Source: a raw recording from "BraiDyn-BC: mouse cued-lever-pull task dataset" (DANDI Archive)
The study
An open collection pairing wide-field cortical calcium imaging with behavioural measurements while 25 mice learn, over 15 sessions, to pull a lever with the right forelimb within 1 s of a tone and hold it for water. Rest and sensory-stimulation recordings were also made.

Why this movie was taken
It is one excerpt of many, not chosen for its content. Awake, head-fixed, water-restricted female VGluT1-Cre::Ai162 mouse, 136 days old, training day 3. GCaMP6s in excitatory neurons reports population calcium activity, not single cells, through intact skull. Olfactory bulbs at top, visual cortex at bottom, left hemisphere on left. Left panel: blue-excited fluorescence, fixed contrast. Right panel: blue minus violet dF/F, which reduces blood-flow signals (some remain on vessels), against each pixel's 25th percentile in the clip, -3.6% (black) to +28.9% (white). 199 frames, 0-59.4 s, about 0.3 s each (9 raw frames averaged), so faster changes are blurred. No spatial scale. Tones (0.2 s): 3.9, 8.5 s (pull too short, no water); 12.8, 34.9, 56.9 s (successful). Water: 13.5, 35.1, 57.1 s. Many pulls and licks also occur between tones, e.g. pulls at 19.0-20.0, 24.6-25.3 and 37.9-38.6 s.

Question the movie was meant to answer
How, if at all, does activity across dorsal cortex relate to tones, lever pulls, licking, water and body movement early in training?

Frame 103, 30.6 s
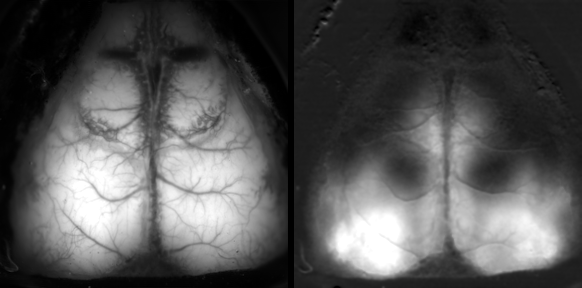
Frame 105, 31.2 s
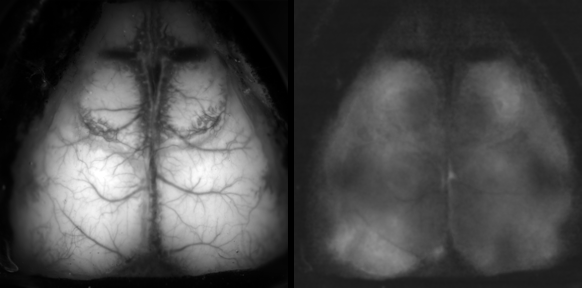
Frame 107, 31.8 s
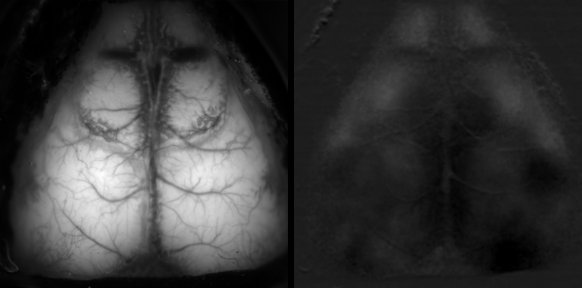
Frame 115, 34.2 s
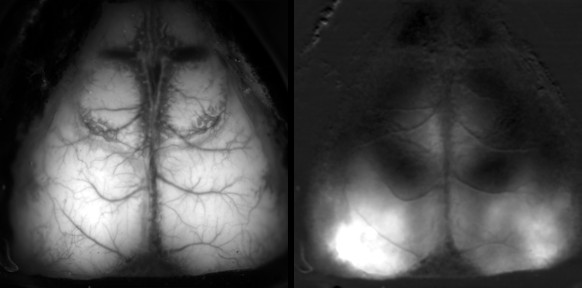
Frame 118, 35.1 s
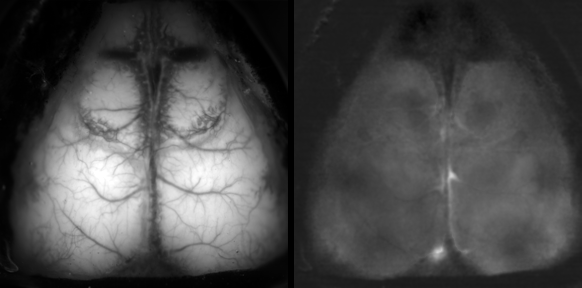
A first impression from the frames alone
Two near-saturating visual bursts 3.6 s apart coincide with a small brain or skull displacement, one of them while the load sensor reads near-stillness. Seen: visual cortex surges at 30.3-30.6 s and again at 34.2 s, strongest on the left, with medial cortex raised. In the same frames thin relief edges appear along frontal vessels and beside the skull. The notes measure the shift as too small to create the signal, and report the surge in raw fluorescence too. New point: the load sensor was almost still over 32-34 s and no lick or pull was recorded, so the displacement hints at a movement the sensors missed. Inference: a postural brace, facial or eye movement, breath or startle may accompany these bursts, and 'visual activity in stillness' may be the wrong label. Visual input or an internal event remains possible.

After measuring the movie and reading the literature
Brain-image shift likely made by motion correction
Two strong flashes of activity at the back of one mouse's cortex appear real, but the tiny image shift seen with them is best explained by the image-alignment step being pulled by the brightening, so it is not evidence of a hidden movement.

At 30.6 and 34.2 s the visual cortex of this mouse brightens by up to 27%, joined by retrosplenial and medial frontal cortex. Raw and blood-flow-corrected signals agree, so the two bursts are most likely population activity. Similar events occur in the same mouse at rest and on day 8, not in the clips of three other mice.

The relief edges are real too: the whole picture, skull included, shifts along the front-back axis by -0.27 and -0.24 px. The first reader took this as a hint of unrecorded movement. The direct test, using uncorrected frames, shift vectors and face video, could not be run here. What could be tested favours another cause.

The frames were already motion-corrected by aligning blue, calcium-sensitive images to their time average. Such an aligner can be pulled by brightness. A motionless image lit with the measured activity is misplaced by +0.24 and +0.22 px, so correcting for it would leave about the observed shift with opposite sign. Over the minute r = -0.88, or -0.84 without the bursts. All 21 shift events here, and 94 of 98 in six movies from four mice, go in the predicted direction. Activity explains 77% of the shift variance here; pulls add nothing. Uniform light gives no shift, a front-back flipped pattern reverses it, and a simulated 1 px movement is corrected away. When visual cortex reached 20% at 10.2 s without the same front-back imbalance, the shift was small, as predicted.

The fit is not perfect. Four events lack the predicted sign, 23 more are predicted at under half size, and 71 of 235 frames with a sizeable predicted bias hardly move. In other mice activity explains only 21-52% of variance, and the small sideways shifts are unexplained. A simulated half-pixel movement left a larger residual (-0.35) in one burst. My registration stands in for the authors' and its settings are unknown. A minor contribution from movement therefore remains possible.

The stillness claim fails on timing in both cases: the second peak falls in the load bin reading 0.7, not 0.1, and the first overlaps a pull and lick. Peaks are not more common before pulls than chance.

The shift would change the visual signal by about -0.6%. It can make false edges on vessels and skull, which should not be read as behaviour. The same kind of bias is known from fMRI. The trigger of the bursts is untested; eye, face and full-rate load records, and registration of raw violet frames, could settle it.

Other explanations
1. Real rigid head/brain displacement missed by the sensors (about 5% as main source). For: imperfect fit above; coarse load data. Against: size, sign and timing predicted with no movement; a 1 px movement is removed in simulation; pulls add almost nothing to activity; max |dy| does not follow load in the five movies tested (rho -0.18 to 0.12, all n.s.; weak at 2 s). This argues about the shift only: a movement may still have accompanied the bursts.
2. Shift creates bursts: excluded at this size (-0.6% against 27%).
3. Non-rigid motion or focus change (about 3%). Against: 16 of 16 patches, skull included, move the same way in both bursts. Patch sizes differ by up to twofold, so a small non-rigid part is not excluded.
4. Excerpting, averaging, display: 9-frame averaging blurs and cannot itself create a shift; the 25th-percentile baseline does not enter the left panel. About 0.9% of left-panel pixels clip at frame 103, but dark off-brain patches move equally. 8-bit gamma display limits precision. The authors' upstream registration could produce the shift, and is my explanation.
5. Bursts as preparation for a pull: 3 of 7 here precede a pull by up to 1 s (43% against 37% by chance, p 0.49); no excess in the 5 of 6 movies tested, underpowered.
6. Bursts as epileptiform events (about 4%): usually antero-lateral and reported absent by the authors; 0.3 s sampling cannot exclude them.
7. Spontaneous occipital-retrosplenial pattern, or eye, face or visual input: untested. Experiments were in darkness.

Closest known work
PMC12247554 (opened), nearest: resting-state global brain activity biases fMRI motion estimates through front-back and up-down asymmetry. Same: asymmetric activity pulls registration. Differs: human BOLD, not mouse calcium imaging. Left as new: only an instance in one wide-field dataset (six clips, four mice), mechanism inferred. It cites Freire & Mangin 2001 and Freire et al. 2002 (not opened; a check did not find them).
PMC12307678 (opened): source, method only.
PMC5604087 (opened): aberrant GCaMP6 events, mostly antero-lateral; pattern differs.
PMC9653484 (opened): occipital-retrosplenial events in REM, and a REM-like pattern in other states. Similar area; different state; registration bias not seen in what I read.
PMC9142688, PMC9265215, PMC5559509, PMC6305597 (not opened): calcium-imaging motion correction. Title/abstract searches 14, 19, 26, 27 showed no report of this bias in wide-field imaging.

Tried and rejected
Shift making the bursts. Bursts as pre-pull events (chance level, 5 movies). Load relation (none, coarse). Lever pulls as the source of the shift (0-9% of variance; at most 4 points added to activity). A 0.1 px step in dy as registration fingerprint: a spacing of 0.088-0.106 px in 4 of 6 movies, none in 2; support only. A check failed on a library argument and was rerun as a check. The two burst maps agree (0.93) and resemble same-mouse events (0.73-0.85); the 33.3 s event less so (0.54-0.56; a check, sessions not co-registered).

